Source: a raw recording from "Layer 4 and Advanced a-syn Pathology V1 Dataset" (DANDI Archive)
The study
The authors inject alpha-synuclein preformed fibrils, which seed Lewy-like aggregates, into mouse primary visual cortex (V1) and image neuronal calcium there in living mice. One part covers layer 4 at 3-6 months; this file belongs to the late-stage part, in Thy1-jRGECO1a mice.

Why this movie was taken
It is one of many runs collected to follow V1 activity, not chosen for its content. Mouse 1163 was imaged 12 months after injection; the file does not say whether it received fibrils or was a control. The run is labelled DG, read as drifting gratings; stimulus times are not stored. Two-photon imaging shows jRGECO1a, a red calcium indicator in excitatory neurons that brightens when they fire and does not label aggregates. Left: fluorescence. Right: rise above each pixel's 30th percentile in this clip (dF/F), black 0% to white +61%; fine speckle is noise, embossed edges are tissue motion. The clip spans 59.6 s of a longer run (raw frames 85-684 of 1500, 10 per s); each of 150 frames averages four, so about 0.4 s apart. Frames were rigidly aligned and smoothed in space and time, so brief events are blurred. No bleaching correction; scale not recorded; orientation uncertain.

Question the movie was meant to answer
During a visual stimulation run, does calcium fluorescence in this field of V1 change, and if so where and when?

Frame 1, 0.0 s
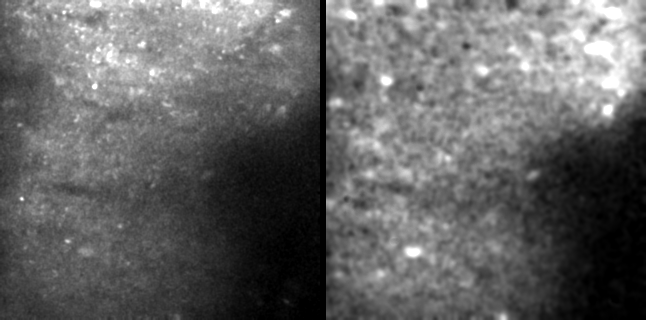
The tissue is primary visual cortex of a living mouse, where excitatory neurons carry jRGECO1a. When they spike, calcium enters through voltage-gated channels, binds the indicator and brightens it; the signal then decays over a few hundred milliseconds or more as calcium is cleared. Cell bodies report single neurons, while the haze between them is neuropil, the pooled dendrites and axons of many cells. In healthy V1, drifting gratings drive sparse, orientation-selective groups of neurons, and the run tests how this field responds at a late stage, 12 months after injection. Whether this mouse received fibrils is unknown.

The network seems to be in a raised state as the clip opens: dF/F is moderately elevated across most of the neuropil, with several compact, probably soma-sized hotspots well above it, clustered along the upper border of the dark zone. That breadth suggests shared population activity, though a small shift in focus could add to it, and one frame cannot tie it to a grating. The dark zone gives little signal, perhaps because a vessel or the window edge blocks light, so its low dF/F does not show silent neurons. The small bright puncta in the raw fluorescence with no matching dF/F are probably indicator deposits or age-related lipofuscin, rather than firing cells.

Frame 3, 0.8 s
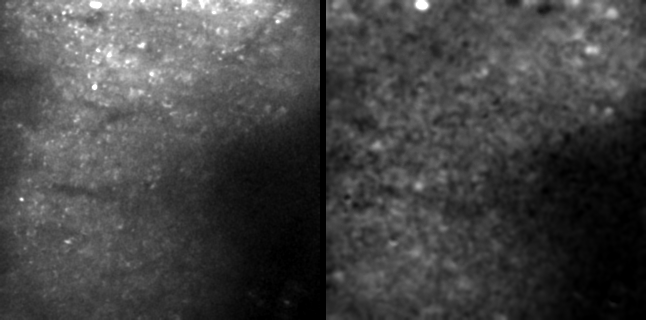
The active population is winding down: neuropil and most cell-body signals fall together, with the largest drop in the first 0.4 s and a smaller one after it. This front-loaded decay is what calcium clearance would produce once firing drops, as pumps and exchangers remove cytosolic calcium and jRGECO1a releases it, although smoothing blurs the true rate. The soma-sized hotspots above the dark zone fade in place, and one isolated cell far from them dims and then merges into the neuropil. Because the fall is shared by cells and neuropil, it probably reflects less common input, from the end of a grating or a change in brain state; without stimulus times these cannot be separated.

A small focus shift may contribute, since some cell outlines in the raw image also weaken. One spot at the upper edge stays high, so it could be a cell still firing or a bright structure moved by tissue motion.

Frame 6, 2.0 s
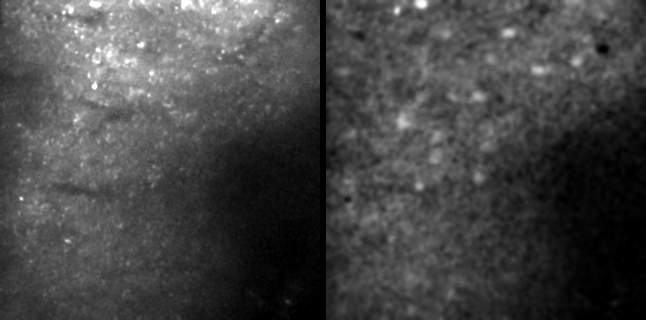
A new, sparse set of neurons becomes active after the decline, while the neuropil rises only modestly. Several soma-sized spots emerge in the middle of the field from about 1.2 s and strengthen by 1.6 s. By 2.0 s one of these cells is still bright and broader, two others have dimmed, and further spots have come up closer to the dark zone and toward the upper part of the field. The cells therefore rise and fall at different times, most of them away from the opening hotspots, which suggests recruitment of a different group rather than a rebound of the first.

A new grating direction could do this by driving differently tuned cells, but so could spontaneous activity, and the stimulus times are missing. A focus shift would tend to change many cells at once, so the staggering favours firing. The sharp dark spot that appears near the upper dark-zone border is one of the opening hotspot neurons returning to rest: its raw signal has roughly halved since 0.0 s but is still no lower than the neuropil around it. It looks dark only because this cell's own reference level in the clip is high. A second bright spot joins the persistent one at the upper edge.

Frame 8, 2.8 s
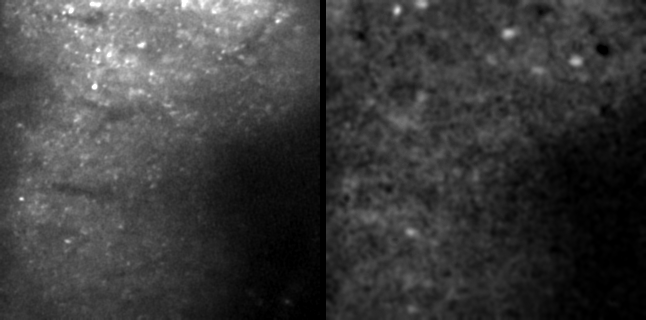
The second group of neurons falls quiet within about 0.8 s, and the neuropil sinks with it, below its level at 2.0 s. Most mid-field cells lose much of their signal by 2.4 s and have nearly merged into the background by 2.8 s; the brightest, broadest one lingers only as a diffuse patch. This is again what calcium clearance after a short bout of firing would give, and the shared fall suggests that common input has dropped.

A few cells do not follow. In the upper field, one peaks at 2.4 s and stays bright, another strengthens through 2.8 s while its neighbour dims, and a separate spot comes up in the lower field. These opposite changes against a falling background argue for independent, probably continued firing in individual cells rather than a uniform focus shift. The persistent dark spot is the upper border neuron still at rest, close to its local neuropil in raw fluorescence, so it shows neither displacement nor active suppression. Neither fall can be tied to a grating.

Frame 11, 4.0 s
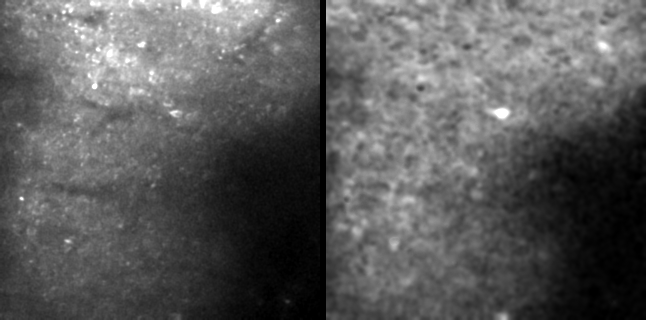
The network swings from its quietest point so far into a broad rise. Neuropil is lowest at 3.2 s, has covered about a quarter of the climb by 3.6 s, then rises steeply across the tissue outside the dark zone by 4.0 s. Such a shared increase probably reflects common input reaching many dendrites and axons, either a grating onset or a change in brain state such as arousal.

One neuron by the dark-zone border rises with the neuropil rather than ahead of it: it appears faintly at 3.6 s and becomes the brightest cell by 4.0 s, also standing out in raw fluorescence. Its tapered extension is probably a proximal dendrite filling with calcium along with the soma. The earlier independent cells have meanwhile faded at different times.

The old dark spot is gone by 3.6 s because the upper border neuron there is brightening again; by 4.0 s its soma shows in raw fluorescence. That is a cell rejoining the active population, not tissue moving. Granules stay about as crisp as before, so firing is the better reading of the neuropil rise, though a small focal drift cannot be excluded.

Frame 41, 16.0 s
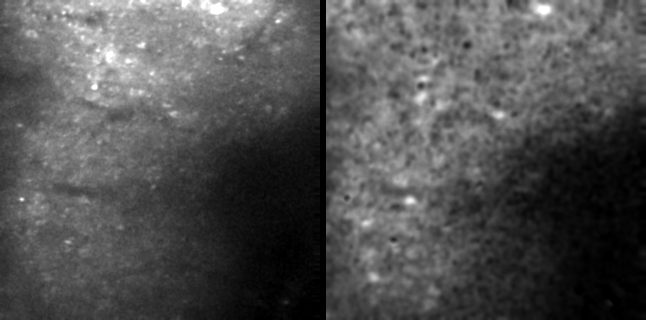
The population now repeats a cycle of surge and quiet, with partly the same neurons each time. Neuropil peaks at 4.4, 8.4 and 12.0 s, each peak lower than the last (about 32, 27 and 17% dF/F), and sinks to about 9% at 6.0 s, 5% at 10.4 s and near zero at 14.0 s, before climbing steeply again by 16.0 s. Some of that decline is a slow dimming of the whole field. Spacing near 4 s favours a timed drive, probably gratings, over chance swings in arousal.

Different cells join different surges. The upper border neuron fires in each one up to 12.0 s. The neuron that dominated at 4.0 s is bright at 4.4 and 8.4 s, is nearly absent at 12.0 s and returns at 16.0 s, while a third cell, just below the upper one, joins only at 4.4 and 8.4 s. Such selectivity would fit different preferred directions. At 12.8 s one fading cell looks crescent-shaped, as expected when indicator fills the cytoplasm around an unlabelled nucleus.

The small dark spots at 16.0 s sit on persistent puncta that brighten by only about half as much as their surroundings, so they are probably calcium-insensitive granules; in Thy1-jRGECO1a mice the indicator accumulates in lysosomes (PMC6181368). The image also blurs at 16.0 s, so motion may deepen these spots.

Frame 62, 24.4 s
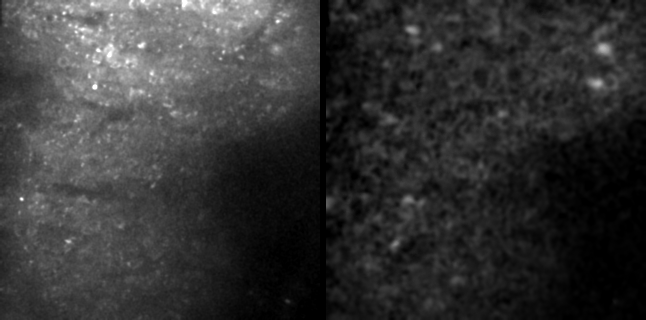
The network passes through two full surges and then a smaller third one. Neuropil peaks at 16.4 s (about 27% dF/F), falls to about 1% by 19.2 s, surges again at 20.0 s (16%), and is nearly silent by 21.6 s. A weak, uneven rise with a few cells follows at 22.4 to 22.8 s and dips, before the neuropil lifts to about 9% at 24.0 to 24.4 s. The four-second rhythm therefore continues with a falling amplitude, which probably reflects repeated common input.

The neurons by the dark-zone border separate further. The upper one fires in all three surges. A lower border neuron joins at 16.8 s, stays raised for more than a second after the neuropil has fallen, and fires again at 20.4 s; by 24.4 s it is quiet and the middle cell between them is active instead. A lower-field neuron flashes at 18.0 s, between surges, so not all firing follows the shared drive.

The image blurs during the surges at 16.4 and 20.0 s, so movement probably accompanied them, but the puncta stay crisp at 24.4 s. The rhythm therefore does not need motion, although motion may have altered the larger rises.

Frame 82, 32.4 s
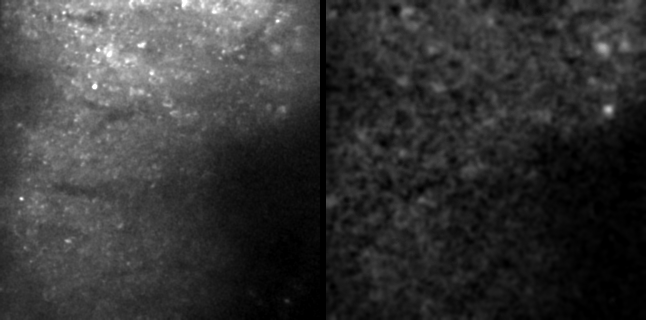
The network has gone through another surge and near-complete silence, and has only modestly recovered. The 24.4 s rise decays to near baseline by 26.0 s, neuropil then climbs to about 18% dF/F at 28.4 s with scattered bright somata in upper, middle and lower field, and by 30.4 s it is near baseline again. That sequence keeps the four-second rhythm and fits common input arriving and withdrawing. The upper border neuron and the neuron that dominated at 4.0 s both fire strongly at 28.4 s. Raw structure is streaked and blurred at that moment, so the animal or tissue probably moved. Movement, or arousal that came with it, could have enlarged this surge.

Firing outlasts the surge in single cells. The lower border neuron peaks at 29.2 s, when neuropil is already falling, and a close neighbour appears beside it at 30.0 to 30.4 s. A lower-field neuron, the one that flashed at 18.0 s, stands out from 29.6 s, peaks at 30.0 s with a triangular, pyramidal-like soma in raw fluorescence while the puncta are sharp, and fades by 30.8 s. A few mid-field cells appear briefly at 31.2 s, before the neuropil lifts to about 9% at 32.0 to 32.4 s with the upper and lower border neurons, suggesting recurrent recruitment of certain neurons.

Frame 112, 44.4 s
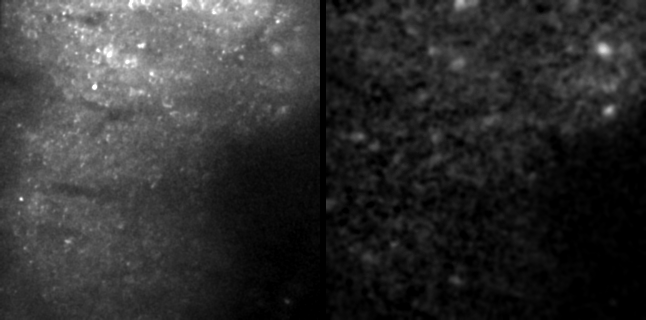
The network runs through three more surges separated by silence, each recruiting a slightly different set of neurons. Neuropil is at baseline from 33.2 to 34.4 s, reaches about 9% dF/F at 36.4 s, falls silent by 37.6 s, reaches about 9% again at 40.0 to 40.4 s, stays silent from 41.2 to 43.2 s, and returns to about 6% at 44.4 s. The silent stretches fit withdrawal of common input, but the field as a whole is dimmer by now, so zero dF/F does not prove that firing has stopped.

The upper border neuron fires in every surge, at amplitudes not clearly smaller than in the first seconds, and its soma shows in raw fluorescence at 44.4 s. The lower border neuron joins at 40.8 and 44.4 s but barely at 36.4 s, when the neuron that dominated at 4.0 s fires instead. The border cells therefore share timing without being locked together. At 44.0 s a mid-field cell peaks and then dims by 44.4 s as an upper-field cell brightens, which again favours firing over uniform drift.

Around 40 s the image is streaked and puncta fail to brighten or dim slightly, so movement complicates that surge. The 44.4 s surge comes with crisp puncta, so movement is not needed for the rhythm.

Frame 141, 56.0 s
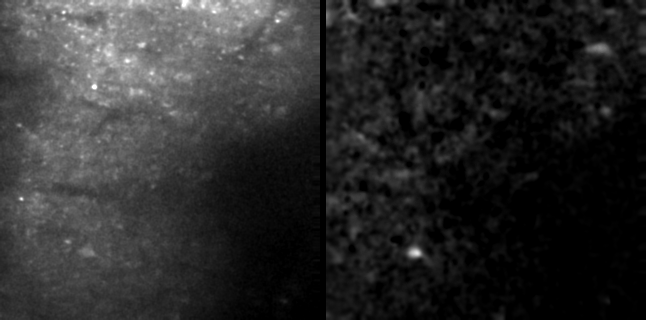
The network surges twice more, weakly, and then begins a third rise led by one conspicuous neuron. Neuropil reaches about 8% dF/F at 48.4 s, is silent from 49.2 to 51.2 s, reaches about 4% at 52.0 to 52.4 s, and stays near baseline from 53.2 to 54.8 s before climbing to about 5% at 56.0 s. The upper border neuron takes part each time. It is joined at 48.4 s by the neuron that dominated at 4.0 s and by several mid- and lower-field cells, and at 52.0 to 52.4 s by a mid-field cell without its lower border partner, so the border cells are not locked together.

A lower-field neuron, faintly visible in raw fluorescence and weakly active at 53.6 to 54.0 s, brightens sharply by 55.6 s and stays bright. Its triangular soma and a thin process stand out, probably filling with calcium during a burst. Puncta blur at 54.8 to 55.2 s, just before this rise, but the same cell showed the same soma at 30.0 s in a sharp image, so it need not be brought into focus to appear; firing is the better explanation. The upper border signal looks stretched at 55.6 to 56.0 s, probably smeared by movement.

Puncta lose signal at 55.2 s while their surroundings gain, so in blurred moments like this one movement does deepen small dark spots.

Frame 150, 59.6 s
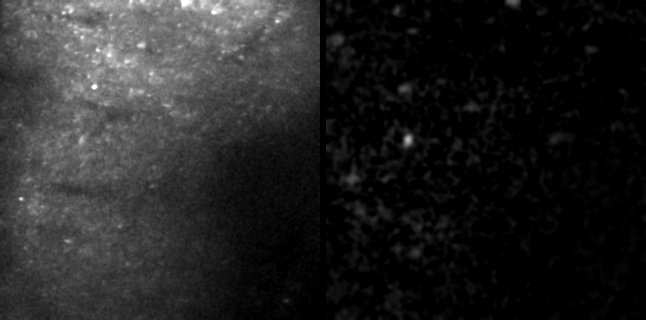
The network makes one more passage from activity to silence and back, with only a modest recovery. Neuropil falls close to baseline by 56.8 s and is nearly silent at 57.2 to 57.6 s, consistent with lost common input. The lower-field pyramidal-like neuron fades through 56.4 s and has almost merged into its surroundings in raw fluorescence by 56.8 s, as expected when a burst ends and calcium is cleared. Puncta sharpen only gradually over the same time, so focus is a lesser contributor. The border neuron that dominated at 4.0 s brightens late, peaks at 56.8 s after the neuropil has fallen, and fades by 57.2 s.

Recruitment then restarts unevenly: several cells appear weakly by 58.4 s, before neuropil lifts at 59.2 s to under 3% dF/F, the weakest rise yet. One mid-field neuron strengthens and stays bright at 59.6 s as neuropil eases, its soma visible in raw fluorescence, which favours continued firing. An upper-edge spot rises during the silence, peaks around 58.4 s and fades; firing or displacement could explain it. No change can be assigned to a particular grating.

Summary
Spikes admit calcium into excitatory V1 neurons and brighten jRGECO1a; clearance then dims it, with neuropil pooling the activity of many processes. The field opened active at 0.0 s, fell by 0.8 s, and recruited a sparse, staggered group at 1.2-2.8 s. Fourteen neuropil surges followed, peaking from 4.4 to 56.0 s at intervals of 4.0 ± 0.3 s, with a faint last rise at 59.2 s. Near-silence separated the later ones, for example at 14.0, 21.6, 33.2-34.4, 41.2-43.2 and 57.2-57.6 s.

Such regularity favours a timed drive, probably gratings, over spontaneous changes of state. Two other grating-labelled runs of this mouse show a similar period, while a spontaneous run of another mouse does not; two grating runs of a third mouse show it at most weakly. In V1 neuropil, responses to drifting gratings are known to be more reliable than those of single cells (PMC5519560). The upper border neuron joined all 14 surges; others joined only some. Blur accompanied several surges (16.4, 20.0, 28.4, 40.0 and 55-56 s), but others were sharp, so movement may have altered their size without creating the rhythm.

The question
Yes for whether, where and when; the cause is unconfirmed. Fluorescence changes across the neuropil outside the dark zone and in scattered somata, most reliably the upper border neuron, about every 4 s. The dark zone hardly changes, which argues against stray stimulus light. Stimulus locking is likely, but without stimulus times it cannot be confirmed or assigned to directions. Frames at 16.0 s (broad surge), 2.8 s (decline with a few active cells), 44.4 s (upper and lower border neurons) and 59.6 s (one mid-field neuron) show the range. Fibril effects cannot be judged.

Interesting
1. Neurons along the dark-zone border share timing but not membership. The upper one joins every surge; the lower one is strong near 16.8, 20.4, 29, 32.4, 40.8 and 44.4 s; the middle one only near 4.4, 8.4 and 24.4 s; and the one seen first at 4.0 s is strongest near 4.4, 9, 16.8, 28.4, 36.4 and 48.4 s. If directions changed between cycles, the upper cell may be broadly tuned or driven by stimulus onset or arousal, and the others more selective. The difference is clear, its cause is not. Test with stimulus logs, tuning curves, blank trials, and pupil and running records.

2. Neuropil surges shrink, from about 24% above the neighbouring troughs to about 11%, and the trough level itself falls about 17%, whereas the upper border neuron shows no clear decline. Uniform bleaching would lower the troughs but not the relative surges, so adaptation or falling arousal may contribute. A later stretch of another run in this mouse shows no such fall, which points to an early-run effect. Test with full-length runs, blank runs at equal laser power, and focus correction.

3. A lower-field neuron with a pyramidal-like soma fires off the shared beat at 18.0 and 30.0 s, yet with the surge at 56.0 s. It could respond to stimulus offset or fire spontaneously. The events are clear, their trigger is not. Test by aligning them to the stimulus log. The dark spot at 2.8 s, by contrast, is just the upper border neuron at rest, near its local neuropil in raw fluorescence, and is not evidence of suppression.

